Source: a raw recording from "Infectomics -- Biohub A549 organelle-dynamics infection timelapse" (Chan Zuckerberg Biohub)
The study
Live A549 human lung adenocarcinoma cells carrying fluorescent reporters are filmed on Mantis, a combined label-free and light-sheet microscope, uninfected or infected with a flavivirus. The collection follows organelles during infection; with this marker it has 30 dengue fields and 6 uninfected fields.

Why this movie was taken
It is one of the fields labelled dengue virus, MOI 5, and was not chosen for what it shows. Left: fluorescence, green = SEC61B (endoplasmic reticulum), magenta = pAL40 (viral infection reporter). From general knowledge, not the record, such sensors are anchored in the endoplasmic reticulum and are designed to enter the nucleus once cut by the viral protease. Right: label-free phase of the same field, one plane. 67 frames, 30 min apart, 3 to 36 h after infection (taking the archive's time as the first frame); 0.227 µm per pixel. Fluorescence is a projection that may miss part of the cells' depth, with gamma 0.7 and fixed contrast; the brightest parts can saturate. Bleaching, drift and focus are uncorrected. Fields of one well can overlap. The available uninfected wells are in row C, which looks unlike row D, so comparison is uncertain.

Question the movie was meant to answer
How do the endoplasmic reticulum, the infection reporter and cell shape behave over time in cells given dengue virus?

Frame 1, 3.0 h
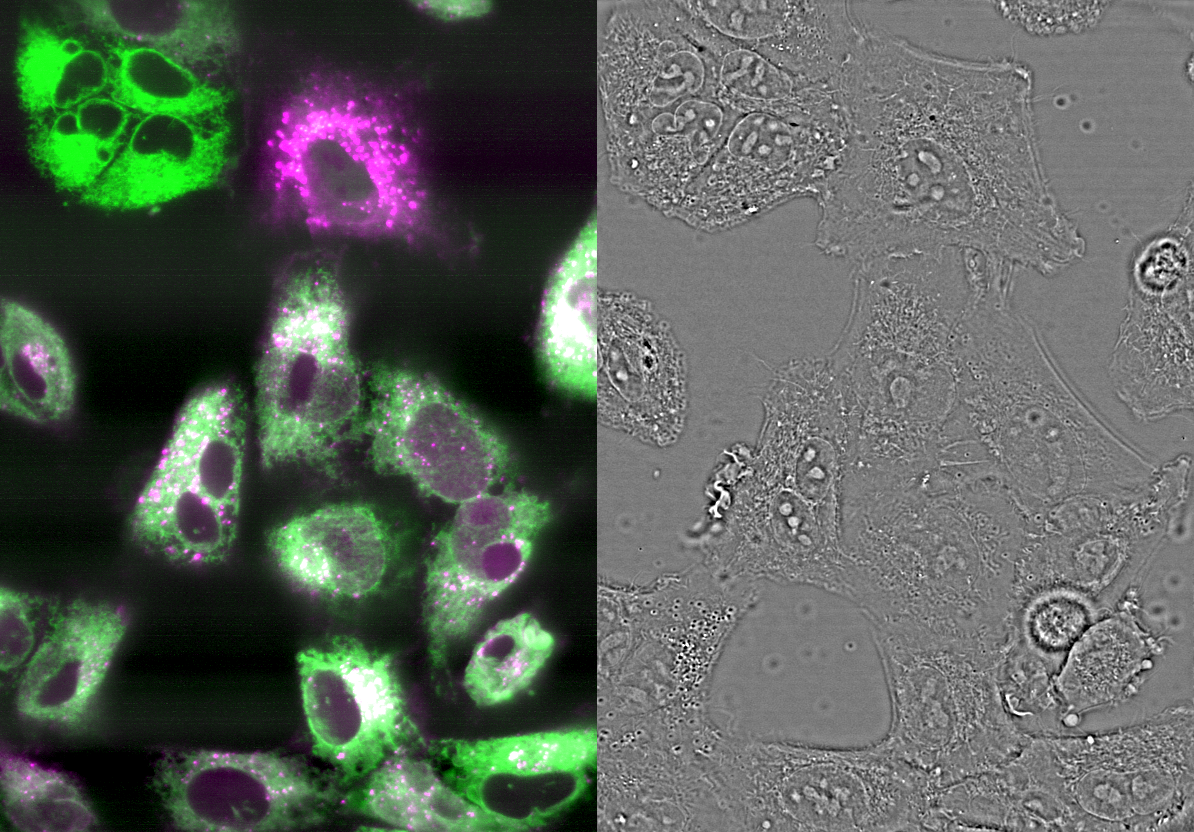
These A549 cells, derived from lung epithelium, carry two reporters. SEC61B, a subunit of the translocon that threads new proteins into or across the endoplasmic reticulum (ER), marks the ER and nuclear envelope. Other work shows that dengue translates its polyprotein at this membrane, cuts it with the viral NS2B-NS3 protease and host enzymes, and folds the ER into replication compartments. The pAL40 sensor should therefore stay at the ER until viral protease frees it to enter the nucleus. The movie tests when that happens, and whether ER and cell shape change with it.

At 3 h most cells appear not to have crossed that threshold, as expected if incoming genomes have made little protease. The sensor lies mainly in the cytoplasm, overlapping the ER and in bright puncta, perhaps aggregates or degradative compartments, while nuclei hold only a dim signal. That faint signal is the baseline for later rises. The ER forms a perinuclear mass thinning to a peripheral network, and most cells are flat and spread with clear nucleoli; a few are already rounded.

Expression is uneven: a tight cluster is rich in SEC61B with little visible sensor, while its neighbour shows the reverse. The cluster could therefore be infected without reporting it, so each cell is best compared with itself.

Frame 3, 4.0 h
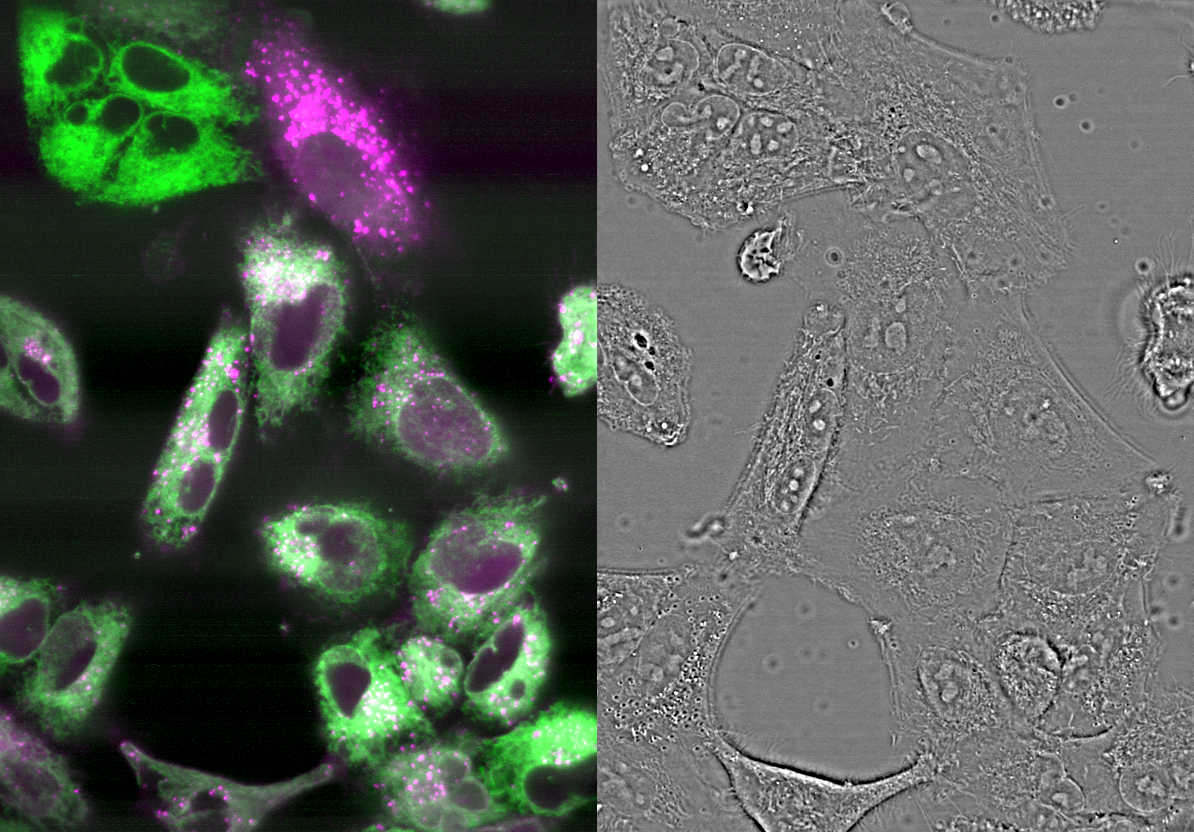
The cells are still behaving as motile epithelial cells, and the sensor has not yet reported clear protease activity. Sensor puncta stay in the cytoplasm and no nucleus shows a sustained rise, which fits early infection but cannot tell infected cells from uninfected ones. The dark nuclear windows that enlarge in several cells probably reflect how much overlying ER the projection captures, not nuclear growth or sensor entry.

Shape changes faster than the reporter. The binucleate cell narrows into a spindle, probably by actomyosin contraction and weakened adhesion along its sides, and carries its ER and puncta with it. The SEC61B-rich cluster extends toward its sensor-rich neighbour, which elongates. Between 3.5 and 4 h two spread cells contract abruptly. The one at the right edge draws in on fine fibres and loses its nuclear window; a lower cell beside the gap pulls into a taut bridge, its clear nucleus replaced by a small irregular space among sensor puncta. Losing the nuclear outline makes entry into mitosis likelier than simple retraction in both. A rounded cell in the lower group is less refractile by 4 h but still round, so it may be starting to attach; rounding is not by itself evidence of viral damage.

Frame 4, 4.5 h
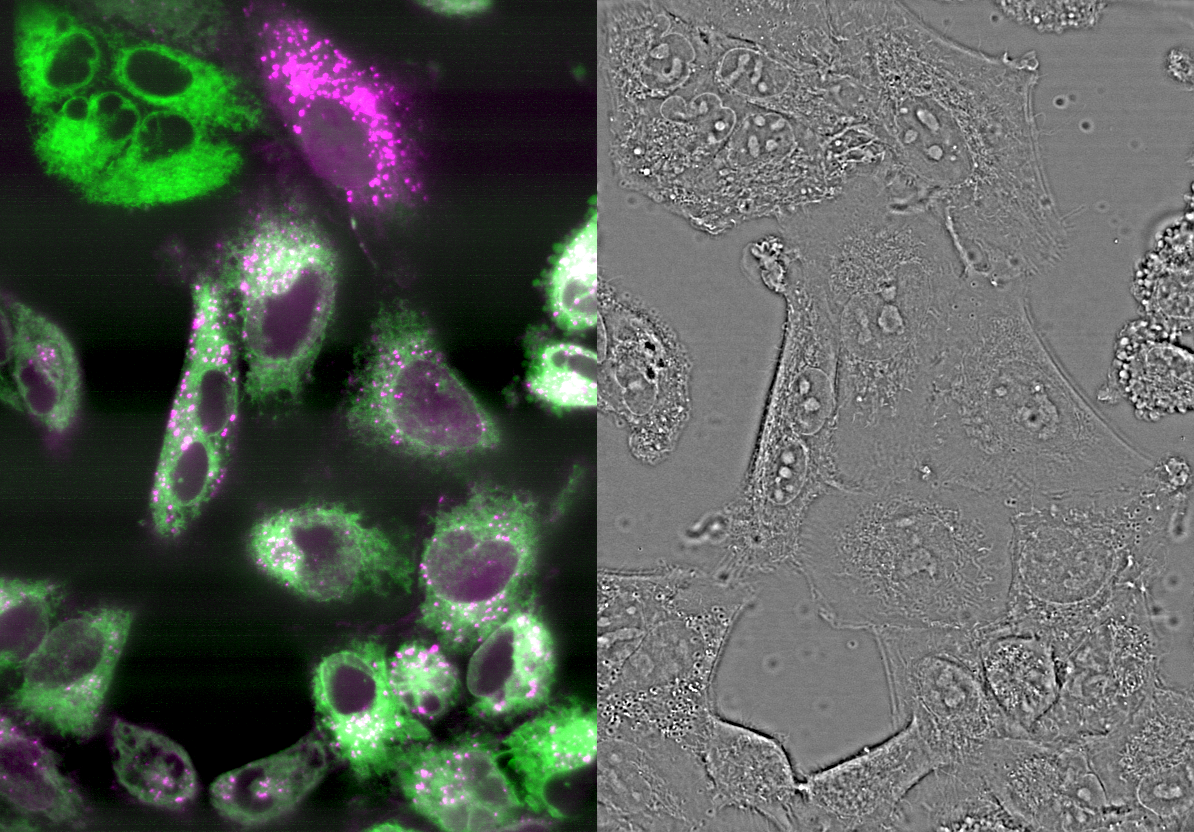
Two cells now look as if they have divided. At the right edge, two compact, blebbing cells with nuclear windows replace the single contracted cell. At 4 h that cell had an indented, SEC61B-rich body with no clear nucleus, so the abrupt contraction was probably mitotic rounding, followed by division and nuclear envelope reassembly. In other cells, cortical actomyosin makes such blebs during late division and they fade as daughters respread; because the frame cuts these cells off, an incoming neighbour or injury remains possible. The bridge-shaped lower cell has become two ER-filled bodies with a narrow cleft between them, each holding small irregular nuclear spaces. It had one nucleus at 3.5 h and none clearly outlined at 4 h, so these are probably late-separating daughters.

Elsewhere, contraction and adhesion keep remodelling the layer. The binucleate cell lengthens and keeps a taut free edge, while the SEC61B-rich cluster withdraws its pointed extension. The sensor-rich cell draws in its lower end, leaving a thin strand.

The sensor remains cytoplasmic and punctate, with no convincing nuclear rise, so these changes cannot be attributed to dengue.

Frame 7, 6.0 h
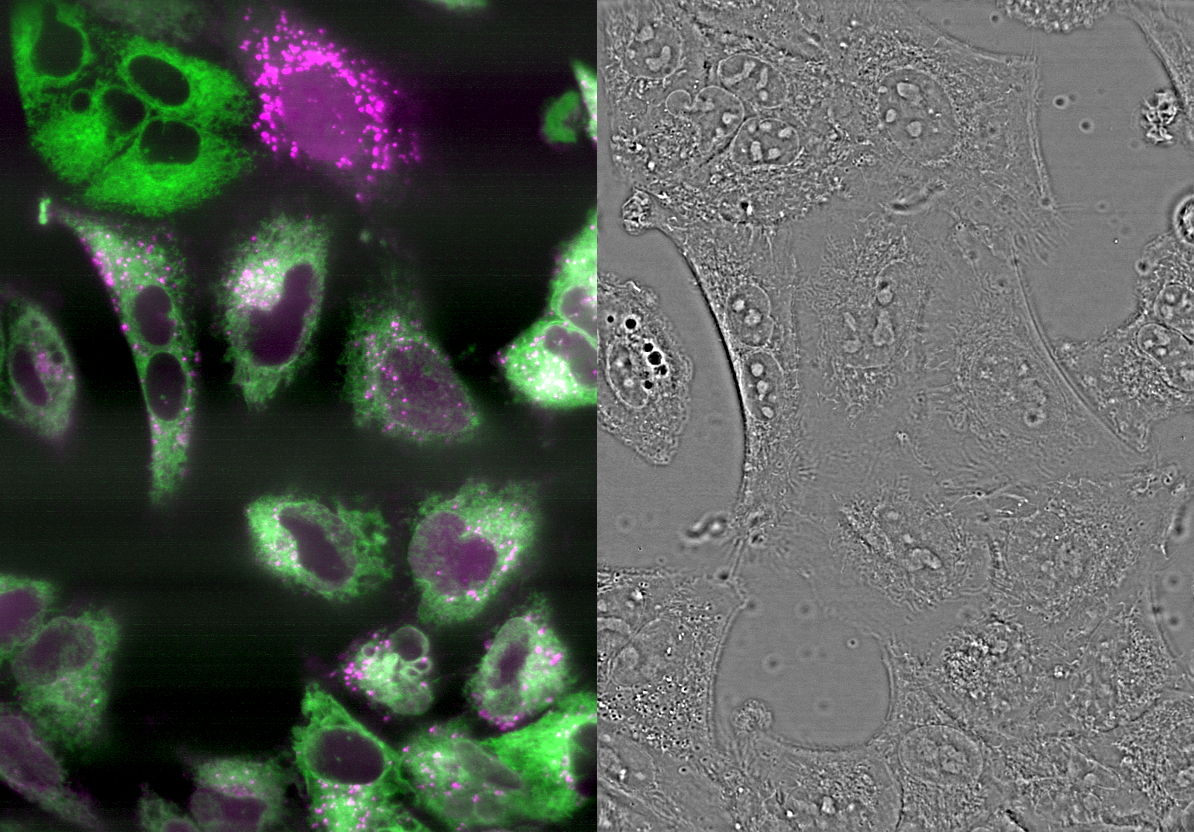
The pair at the right edge is completing what looks like mitotic exit: both cells are still rounded at 5 h, then spread within half an hour, and by 6 h they lie flat with clear nuclei and nucleoli. This recovery supports division and makes injury unlikely.

The small lower cell that was rounded at 4.5 h also flattens, but by 5 h its SEC61B-rich ER encloses several separate round compartments, which persist. Their dim interiors resemble nuclei, so micronuclei or a lobed nucleus after faulty chromosome segregation seem probable; swollen ER vacuoles remain possible without a DNA marker.

The binucleate cell anchors its upper tip beside the SEC61B-rich cluster and draws ER into it, while its smooth, concave free edge suggests actomyosin tension between two adhesions. The sensor-rich cell, stretched until 5.5 h, shortens and rounds by 6 h.

Sensor puncta remain cytoplasmic and no nucleus brightens steadily, so protease activity is still unreported and the abnormal cell cannot be linked to dengue.

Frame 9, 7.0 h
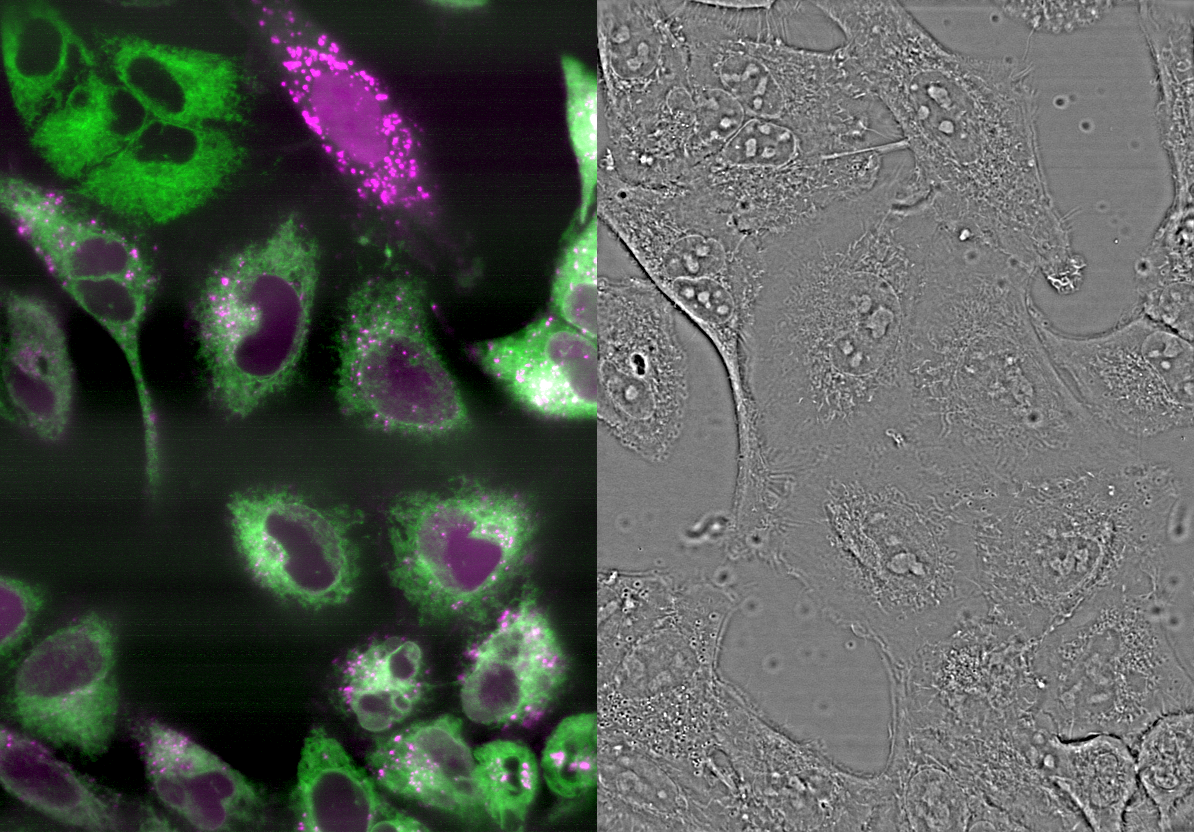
The cells are mainly migrating and changing shape, with no clear sign of viral protease yet. The binucleate cell moves its body and both nuclei along its anchored upper side while its rear thins into a long tail, as expected when actomyosin pulls the cell forward faster than the trailing adhesion releases. The sensor-rich cell, rounded at 6 h, stretches again into a spindle whose far tip ends in a small ruffled or blebbing knob at the gap. Its nuclear signal looks a little stronger, but a narrower, thicker cell would also do this.

At the lower right, the spread SEC61B-rich cell gives way within half an hour to two compact, ER-filled bodies. They may be daughters of a division, but no mitotic stage is seen; rounding or arriving neighbours remain possible.

The cell with several round compartments keeps rearranging them and stays attached, so it is abnormal but not visibly dying. Sensor puncta remain cytoplasmic, and the better-defined nuclear window in its notched-nucleus neighbour probably reflects shifting ER cover.

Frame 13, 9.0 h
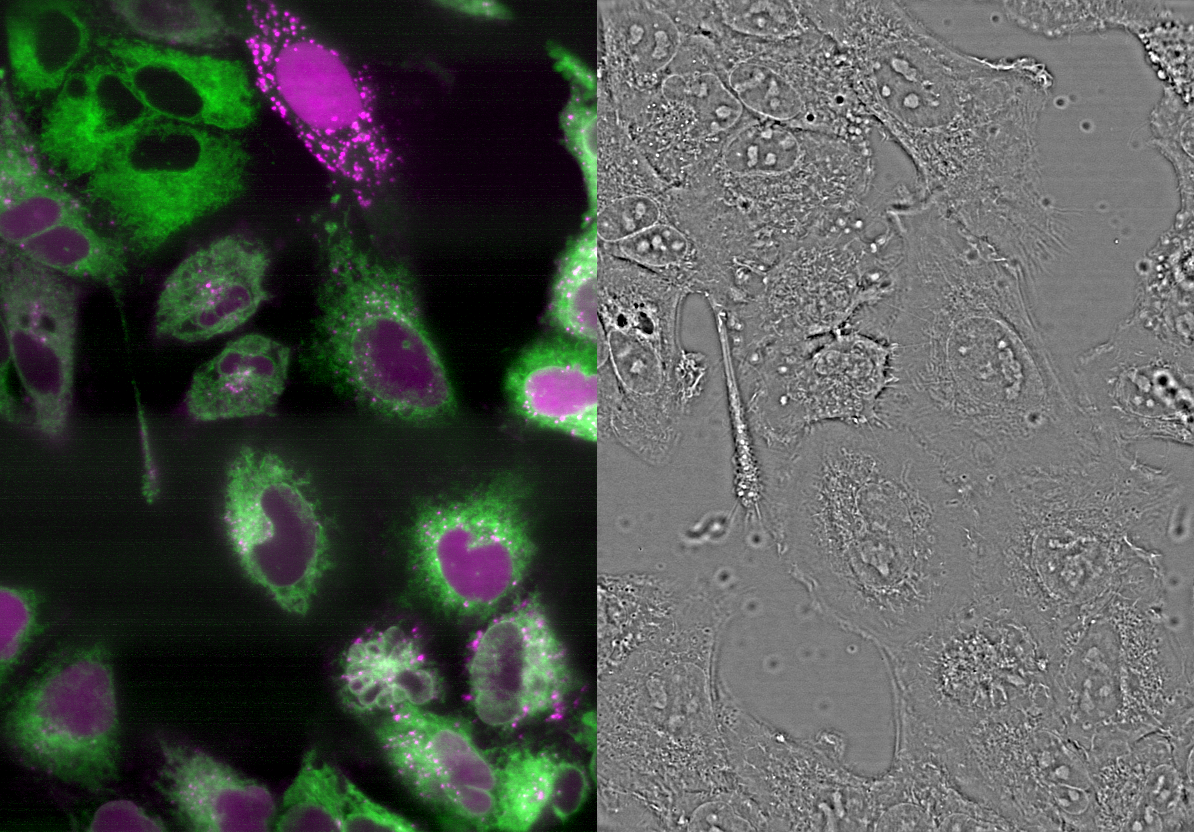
The sensor now begins to enter nuclei in many cells at once, probably because viral protease is releasing it from the ER. The lower of the two right-edge cells changes most: its nuclear signal rises about 2.5-fold from 7 h and outshines its cytoplasm. The sensor-rich cell, the notched-nucleus cell, the binucleate cell and several spread cells along the bottom also brighten without dividing, by roughly a third to a half or more. Thickening does not explain this, because SEC61B over the same nuclei stays level or falls. In other cells with a similar cleavable reporter, nuclear entry begins about 8 h after dengue infection [PMC9640912]. Persistent puncta suggest a pool that is not released, while the SEC61B-rich cluster remains uninformative.

Division continues: the cell with a crescent nucleus is spread at 8 h, then rounds by 8.5 h on retraction fibres, with ER filling its interior and no intact nuclear outline. By 9 h two daughters have small, lobed nuclei re-enclosed by ER. The lower-right compact pair also respreads with clear nuclei, strengthening the division reading; these hold little sensor.

The abnormal cell's compartments multiply into a rosette without another visible mitosis, making ER vacuolation or progressive nuclear lobulation likelier than my earlier micronuclei reading. The binucleate cell advances, but its tail remains anchored.

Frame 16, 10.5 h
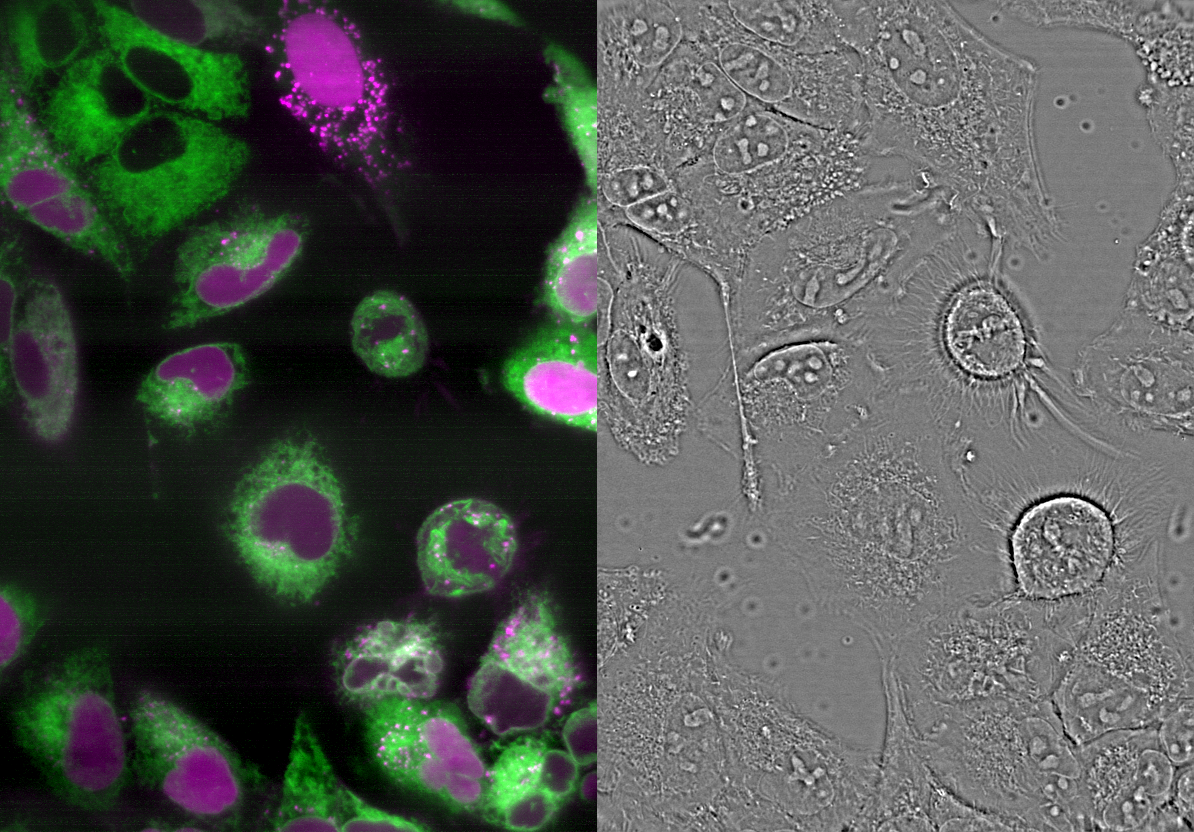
Two more cells enter mitosis, both already importing sensor. The oval-nucleus cell and its notched-nucleus neighbour thicken by 10 h with nuclei still outlined by ER; within the next half hour both become spheres on retraction fibres. Their nuclear outlines disappear and ER is displaced around a central area where phase shows chromosome-like material, a plate-like band in the upper cell suggesting metaphase. The notched cell's nuclear sensor also disperses, consistent with envelope breakdown. Its nucleus had brightened steadily from 7 to 10 h, to nearly twice its earlier level, while SEC61B over it did not, so release of sensor explains the rise better than premitotic thickening.

The earlier daughters regain sensor-filled nuclei by 9.5 h. Division alone does not do this: the pairs that formed at 4.5 h and 7 h re-enclosed dim nuclei. A soluble, importable pool has therefore probably appeared in the meantime, as expected if protease now cuts the sensor. Nondividing cells, including the sensor-rich cell, the right-edge cell, the binucleate cell and several along the bottom, keep filling too.

The rosette resolves into fewer, larger compartments, so it is remodelling rather than steadily fragmenting. The binucleate cell withdraws most of its ER from the tail, which thins but stays anchored.

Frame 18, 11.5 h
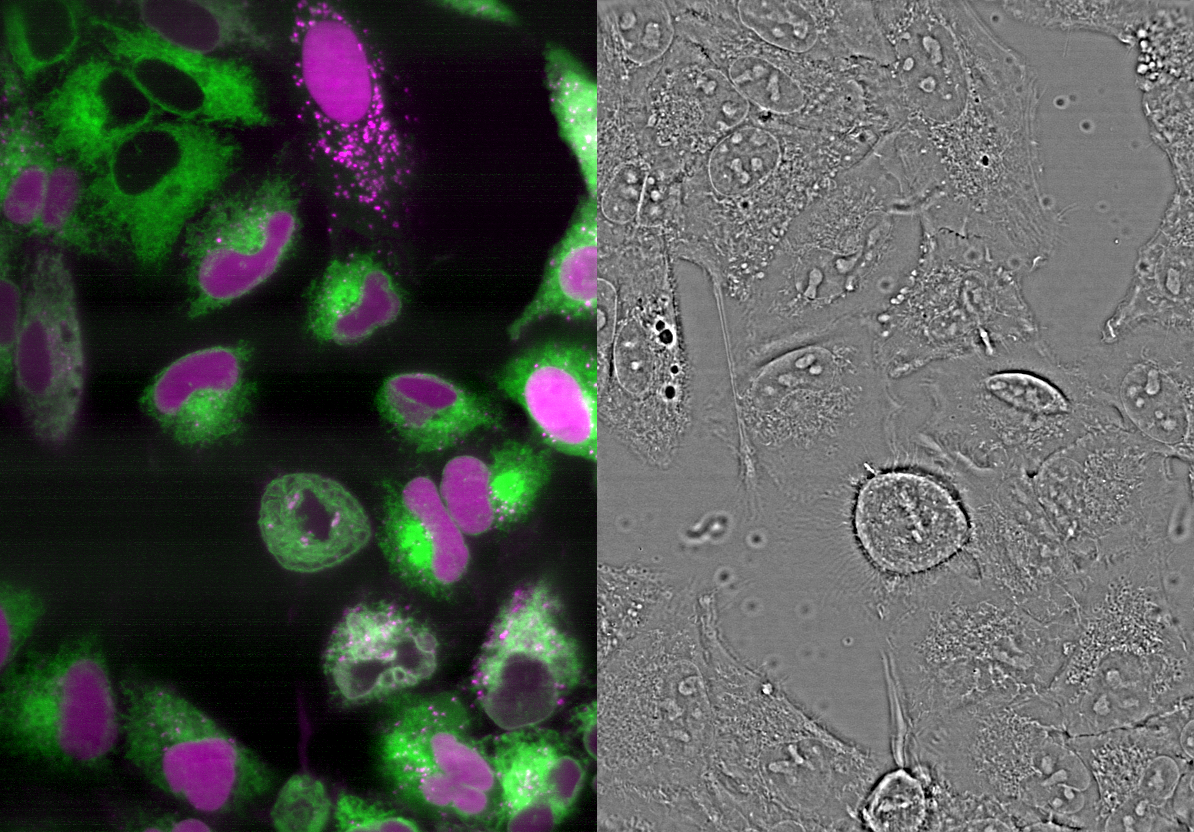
The two cells that were in mitosis complete division, and dengue exposure has not prevented cell-cycle completion in either. By 11 h each sphere has been replaced by two spread cells with ER-bounded nuclei, strongly supporting the earlier mitotic reading. The lower pair's nuclei, patchy at 11 h, are larger and evenly sensor-filled by 11.5 h, while SEC61B concentrates on their outer sides, as ER regathers around each centrosome or begins to be clustered by the virus. The upper pair also regains nuclear sensor, but about half as much, so the importable pool differs between lineages, through sensor expression or the amount already cut.

The broad neighbour with a kidney-shaped nucleus then enters mitosis. An ER-filled nuclear notch deepens by 11 h; half an hour later the cell is round, its nuclear signal is dispersed, and ER layers surround a probable metaphase plate, a chromosome-like band in phase. The lowest cell also contracts into a ball, but its mitotic state is unclear.

Nondividing cells go on filling: beside the two bright cells noted earlier, the cells along the bottom and the upper right-edge cell now hold more sensor in the nucleus than around it. The rosette persists as irregular dark lobes.

